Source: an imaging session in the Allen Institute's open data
# A few cells answer each picture, and the eye helps choose which

Halfway through an hour of looking at pictures, a mouse gave up its task. It stopped licking for water, its pupil widened and it began to sprint. In its primary visual cortex, some cells that had answered a picture faithfully fell nearly silent, and others took their place. It looks as though motivation had rewritten the visual code. Most of the change seems to have a plainer cause: the eye had turned a little. When it flicked back, the old cells tended to return.

Few cells were strongly involved. Of 370 excitatory neurons, only two to seven strongly preferred any one picture. Taken together, the cells were no more active during these long-familiar pictures than in front of a blank screen.

## The circuit and the experiment

The cells lie 175 micrometres deep, in layer 2/3 of the primary visual cortex. Excitatory neurons of this layer combine input from layer 4, from their neighbours and from other areas, and send the result on to higher visual cortex. Each is driven by a limited patch of the retina, its receptive field, and is held in check by local inhibitory neurons, which were not visible here.

The mouse, a male of nearly seven months, made the slow calcium indicator GCaMP6s in its excitatory neurons. A two-photon microscope imaged them 31 times a second. Responses below are percentage increases in a cell's fluorescence, after removing the glow of the surrounding axons and dendrites, the neuropil. A "transient" is a distinct rise of at least 10% that stands well clear of the noise. Transients probably reflect bursts, since imaging of this kind often detects fewer than a tenth of single spikes (Huang and colleagues, eLife, 2021). A quiet cell may therefore still be firing occasionally.

The mouse was head-fixed on a running disc. One of eight natural pictures flashed for 250 milliseconds, followed by 500 milliseconds of grey, over and over. Licking when the picture changed earned water. About 4% of flashes were omitted. Five minutes of grey screen came before and after the task, and the session ended with ten showings of a 30-second film. The mouse had met these pictures in 63 earlier sessions.

Even while working it performed poorly, catching 29 of 87 changes and often licking too early. It quit about 32 minutes into the task and caught none of the remaining 161. It had not become drowsy. Its pupil was 23% wider, and the time it spent running faster than 20 centimetres a second rose from 1% to 30%.

## Familiar pictures add no net activity, but a film does

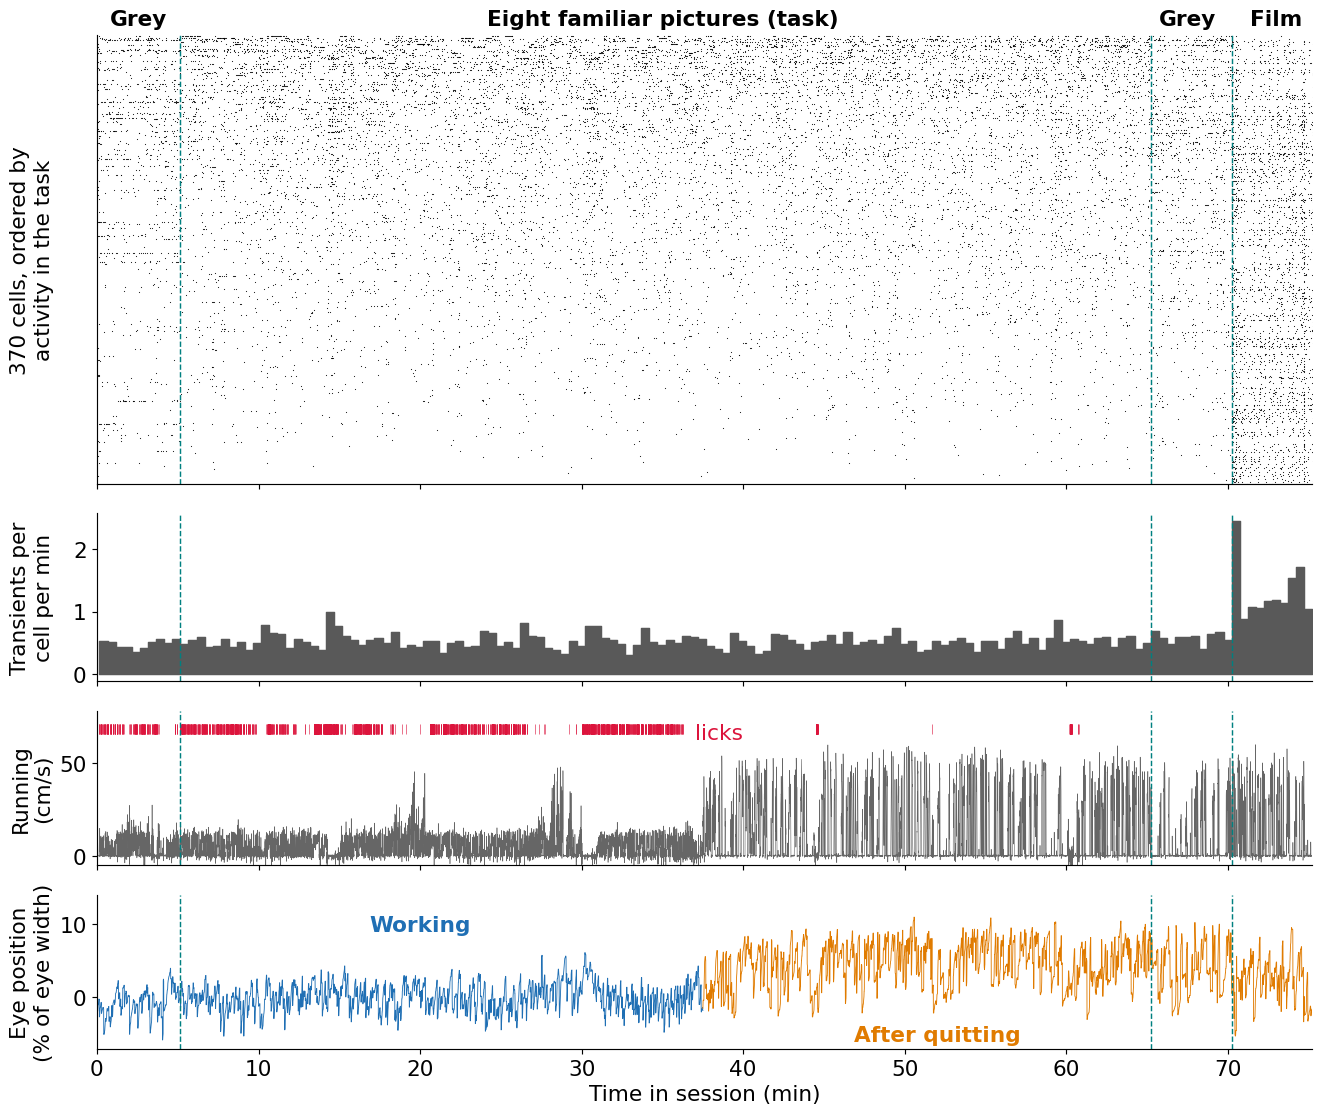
Each dot in the top panel is one transient. The start of the task leaves almost no mark. Cells averaged 0.48 transients a minute on the first grey screen, 0.53 during the pictures and 0.58 on the second grey screen. At any moment of the task about 2% of cells were more than 10% above their resting brightness. The median cell produced 24 transients in an hour that held 4,608 flashes. The median transient was a 20% rise, and only 4% of transients doubled a cell's brightness.

The quiet cells were capable of more. During the film the rate rose to 1.33 a minute. In its five minutes 347 cells were active, against 239 to 277 in any five minutes of the task. Ninety-six cells responded strongly and reproducibly at a particular moment of the film, where about ten would by chance. The first showing was the most powerful, with 452 transients against 165 in the second, but the last nine still averaged more than twice the task rate. Running does not explain the difference, because the film also doubled the rate when the mouse stood still.

The film did not simply amplify the cells that were already busy. A cell's activity rank in the first half of the task predicted its rank in the second half (correlation 0.68) but hardly at all in the film (−0.09).

Other work with this task found that familiar pictures drive layer 2/3 more weakly and more selectively than new ones (Garrett and colleagues, eLife, 2020). Long experience is thus a likely contributor to the quiet. This session cannot prove it, since the film also moves and offers many more views, giving each selective cell more chances to meet its preferred feature.

## A handful of cells is enough to name the picture

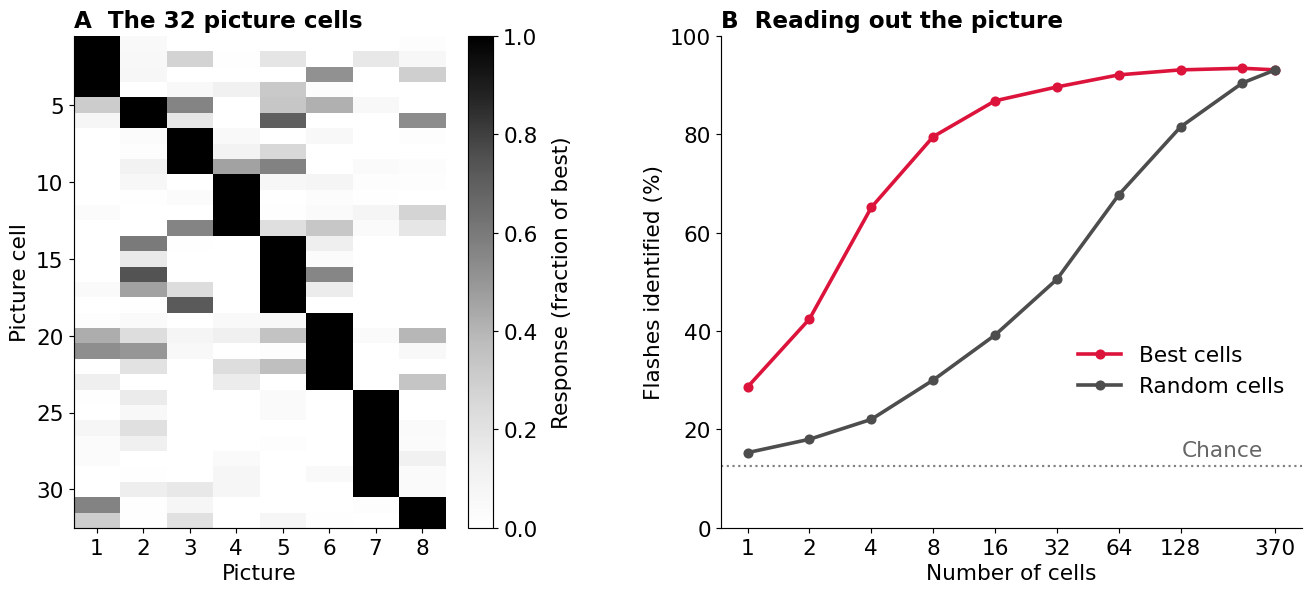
Thirty-two cells, 9% of the population, responded to one picture at least 5% more strongly than to their median picture, in each of two separate sets of trials. One or two would do so by chance. These are called picture cells here. The boundary is a convenience: about 70 cells pass at 2%, and 15 to 20 at 10%.

Picture cells were narrowly tuned. The second-best picture typically drew 31% of the best response. The strongest cell nearly doubled in brightness for its own picture, stood out from its background level on 99% of that picture's 646 flashes, and barely responded to the other seven.

Picture cells were more active in the task than on the grey screen, and fell back during the film. The remaining cells did the opposite, tripling their rate from task to film. Six cells responded strongly to both a picture and the film, close to the eight expected if the two properties were unrelated.

A simple weighted readout, tested on trials it had not learned from, identified the picture on 80% of flashes from just eight well-chosen cells. Chance is 12.5%. Sixteen cells gave 87% and all 370 gave 93%. Eight cells picked at random gave 30%, and it took about 128 random cells to match the best eight. These scores benefit from calcium that builds up as a picture repeats. From the fresh response to a single flash, the best eight gave 66% and all cells 83%. Other work likewise found that a small number of highly responsive neurons suffices to reconstruct a natural image (Yoshida and Ohki, Nature Communications, 2020).

The picture cells have no monopoly, however. Without them the faint signals of the other cells still gave 85%, and the neuropil alone gave 90%, or 56% and 60% from a single flash. Some of that faint cellular signal may be light from neighbouring processes. The likely arrangement is that information about the picture reaches the whole patch, while spike threshold and inhibition let only the best-matched cells turn it into strong firing.

## Eye position helps decide which cells answer

When the mouse quit, 17 of the 32 picture cells changed their response significantly. Ten grew stronger and seven weaker, and twelve changed more than twofold. Yet the picture cells' mean response was 20% before and 19% after, and the picture could be read on 94% and 93% of flashes.

The eye, meanwhile, moved in a sawtooth. It drifted slowly in one horizontal direction, about twice as fast when the mouse was moving, and jumped back about eight times a minute. In the working period, 98% of all jumps, or saccades, went the same way. After the mouse quit, the whole sawtooth moved in the direction of the drift, and the eye sometimes jumped that way as a sprint began. Its typical position shifted by about 5% of the width of the eye opening.

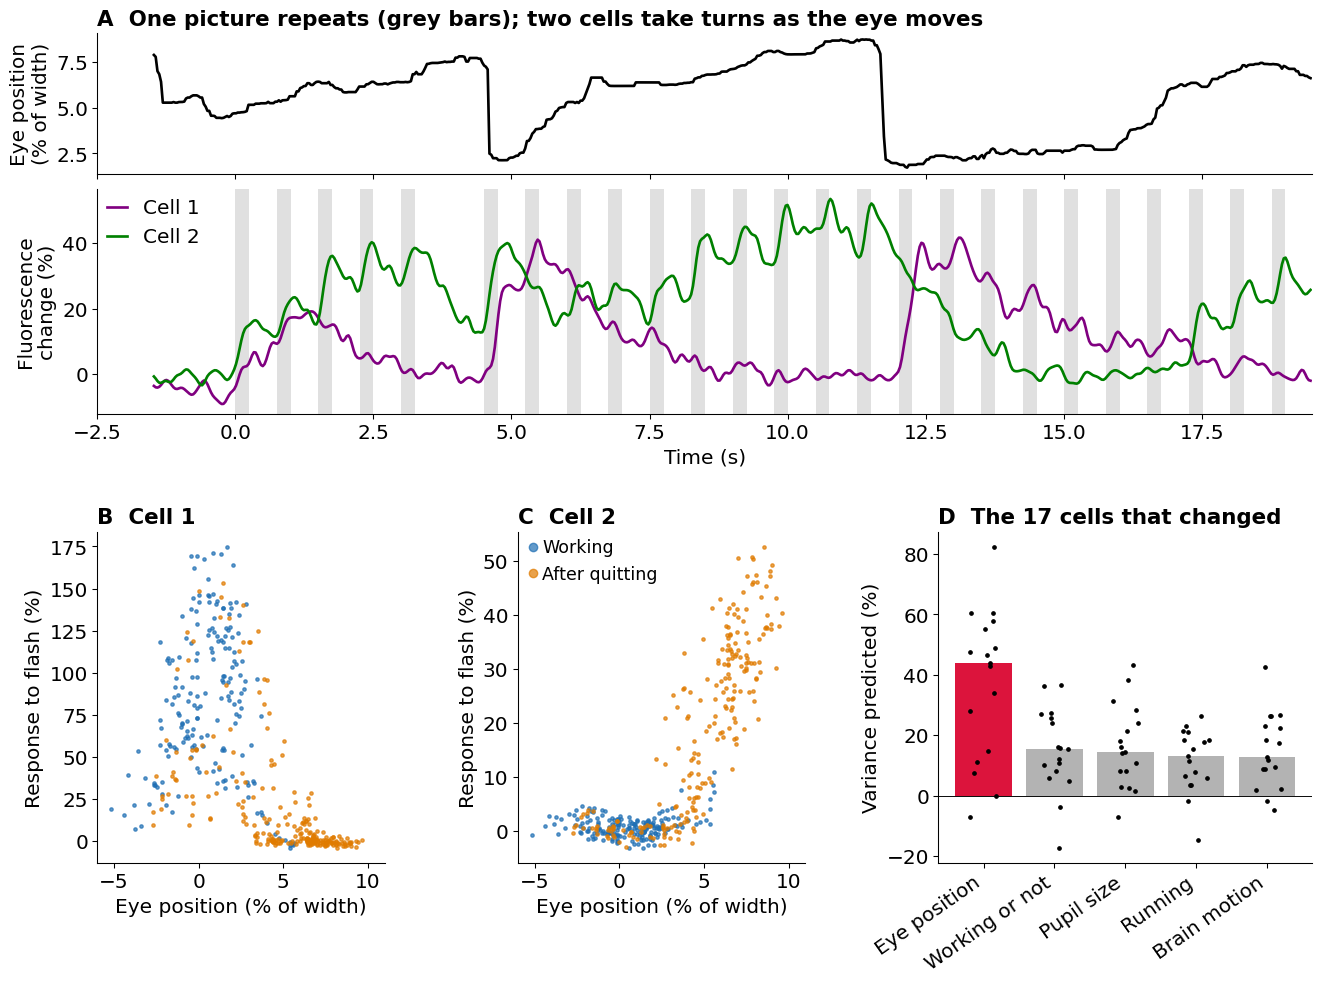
The two cells in the figure prefer the same picture. Cell 1 responds when the eye is near its original position, and Cell 2 only when it has drifted away. While the same picture keeps flashing, they trade places. Flashes from before and after quitting fall on much the same curve.

These are two of the clearest cases. At least half the picture cells depended significantly on eye position, including 14 of the 17 that changed. Among those 17, eye position predicted a median 44% of the variation in response from flash to flash, on trials held aside. Whether the mouse was working predicted 16% and pupil size 15%. Adding running and brain motion to those two reached only 24%. On late flashes when the eye happened to be back in its old range, the difference from the working period shrank by about 70%.

The handover was fast. Across backward saccades after quitting, six cells that favoured the original position went on average from 0.3 to 1.5 times their usual response on the very next flash. Seven that favoured the drifted position fell from 1.9 to 1.0 times. Slow changes in motivation or in the microscope's focus could not do that.

The probable mechanism is simple. Turning the eye slides the picture across the retina, carrying an edge or texture out of one receptive field and into another. In keeping with this, eye position had little effect on these cells while pictures they did not prefer were showing: a typical difference of 0.5%, against 16% for the preferred picture. A signal about eye position that multiplies visual responses would look similar, and cannot be excluded without a map of the receptive fields.

Many cells do not fit. Eye position predicted more than a fifth of the variation in only ten picture cells, and across all 32, running was the best guide about as often as the eye. The two strongest were indifferent to eye position, perhaps because they respond to extended features. Another rose from 3% to 23% after quitting even with the eye in its old range, and may reflect a true change of state. The code as a whole was also sturdier than its members. A readout learned in the working period still identified 89% of later flashes with the eye in its old range, and 77% with the eye far from it.

## Half the picture cells peak after the picture has gone

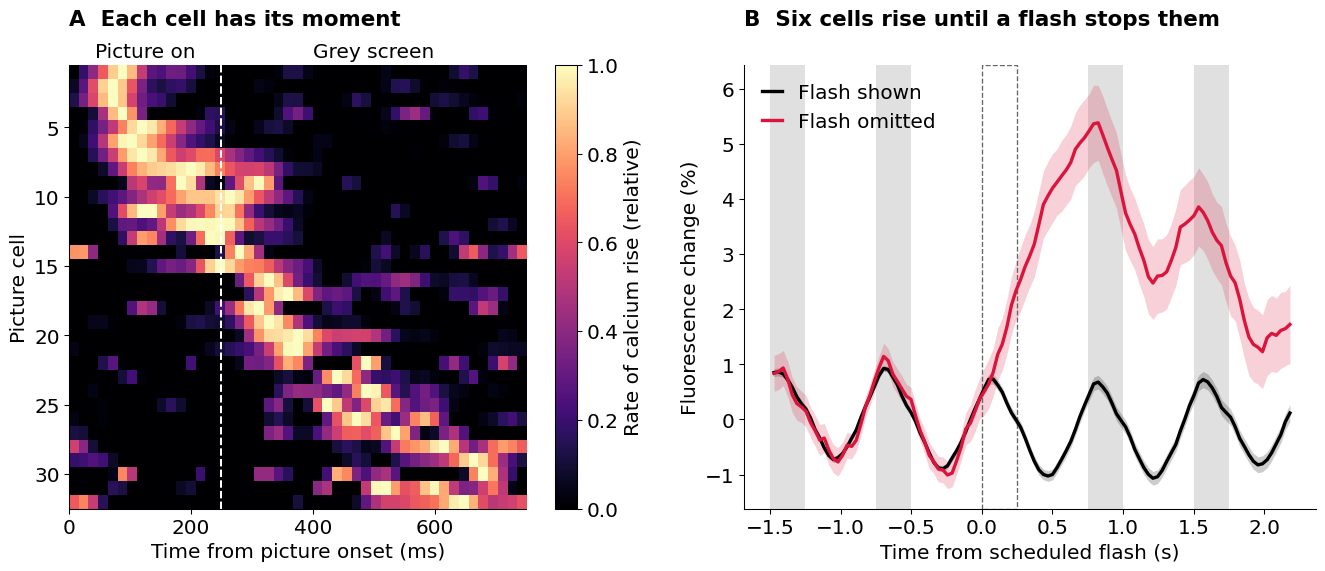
Each picture cell had its own moment in the 750-millisecond cycle, measured as the time when its calcium rose fastest. Seven peaked early, 70 to 130 milliseconds after the picture appeared. Eight peaked between 180 and 280 milliseconds. The other 17 peaked between 310 and 670 milliseconds, when the screen was already grey. The left panel orders the cells using half the trials and shows the other half. A cell's timing typically differed by only 20 milliseconds between the two, although the latest cells were the least sharply timed.

A slow indicator cannot account for this spread, since the same indicator reported the earliest cells within a tenth of a second. Most of the late cells also needed the preceding picture: when it was omitted, their response typically fell to about a sixth. The grey interval therefore contains fresh activity that is specific to the picture just seen.

The cells peaking shortly after the picture vanishes are probably responding to its disappearance, which is itself a patterned change of light on the retina. The later ones may be rebounding from inhibition or responding to an afterimage. Such activity could help to bridge the gap between pictures, but that is a guess.

## An omitted flash releases cells that like a blank screen

Six cells, under 2% of the population, rose by more than 2% when a flash was omitted. About 30 more showed smaller but significant rises, while 55 fell. The population produced 3.0 transients in an omitted cycle, against 2.4 in an ordinary one, but its mean brightness did not change.

It is tempting to read the rises as surprise, but the right panel of the last figure suggests otherwise. The six cells began to rise in ordinary grey intervals too, about a quarter of a second before the next flash was due, and the flash cut them off. When the flash failed to come they carried on climbing, with no visible step at the expected time, until the following flash stopped them.

They were also among the most active cells during the five-minute grey screens, when no flash was due. Five ranked in the top seven of all 370. Their mean signal on grey was two to three times that during the pictures, and it was lowest during the film. Three of them counted among the late picture cells, perhaps because some pictures suppress them less than others.

The simplest account is that these cells are tonically active and that visual patterns inhibit them. An omission gives them longer to recover. Electrical recordings in the same task likewise found that visual cortical firing ramps through an omission without interruption (Nitzan and Buzsáki, Science Advances, 2025). Inhibitory neurons of the VIP class show a similar ramp with familiar pictures (Garrett and colleagues, 2020). A shared circuit is plausible but untested here.

## The cells report the new picture whether or not the mouse acts

A change of picture was a modest event in this circuit. It evoked 2.9 transients across the population, against 2.4 for a repeat. No cell responded by as much as 2% to changes into all eight pictures. Of 14 cells responding strongly to a first flash, 12 were picture cells.

Picture cells responded about 1.3 times as strongly to the first flash as to the sixth through eleventh. That figure allows for calcium left over from earlier flashes, taken to fade with a time constant of 1.5 seconds. It ranges from 1.0 to 1.6 under other reasonable decay times. Pooled over cells, the drop was essentially complete by the second flash. Mild adaptation, through depressing synapses or recruited inhibition, would be enough to produce it.

Accordingly, the early response on its own said little about whether a change had occurred. Depending on the readout, it ranked a change above a repeat 62% to 76% of the time, where chance is 50%. It said much more about which picture was present. The new picture could be identified among the eight on 77% of changes within 300 milliseconds, ahead of the typical lick at 400 milliseconds. Comparing that identity with the previous flash's ranked a change above a repeat 92% of the time, so a circuit with a brief memory could find the change.

The cells still carried the picture when the mouse failed. Over the whole flash cycle, they identified the new picture on 25 of the 29 changes it caught, on 57 of the 58 it missed while working, and on 148 of the 161 after it quit. Picture cells did respond about 1.6 times as strongly on catches as on working-period misses, a tentative difference given so few catches, while the other cells showed none. The lapses probably arose mostly downstream, where pictures are compared and actions chosen.

## Sprinting raises activity when there is something to see

After quitting, the mouse alternated between sprints and standstills. Running raised the transient rate 1.6-fold during the pictures and 2.0-fold during the film, both well beyond chance. During the pictures, 93 cells were significantly more active with running and 37 less. On the grey screen between these two periods the ratio was 0.8. The slow walking before the mouse quit had much the same small effect with or without pictures: 1.3-fold in the task and 1.2-fold on the opening grey screen.

Sprinting thus seems to amplify visual drive more than it supplies drive of its own, though the contrast rests on five minutes of grey. Other work found that excitatory cells respond to locomotion during visual stimulation but largely not in darkness. There, unlike here, a grey screen served nearly as well as a pattern (Pakan and colleagues, eLife, 2016). Neuromodulation and shifts in inhibition are the usual explanations. In this mouse, the faster drift of the eye during running may contribute too.

The influence apparently ran the other way as well. About 28 seconds into the film, the mouse was running at 26 to 58 centimetres a second on nine of the ten showings, an alignment that none of 2,000 random time shifts matched. Something in that scene seems to have set it off, so responses at that moment mix seeing with moving.

## What one session can say

All of this comes from one patch of cortex in one mouse that performed poorly, and the eye's sawtooth may be peculiar to this animal. Motivation, arousal and running changed together, and any of them may have moved the eye. Only cells that could be picked out in the recording were counted, so the true share of strong responders may be smaller still. Within those limits, the layer kept its total activity and its information about the picture nearly constant through a large change in behaviour. The particular cells that carried the picture could change from one flash to the next, and for most of those that changed, the best guide was where the eye was pointing.

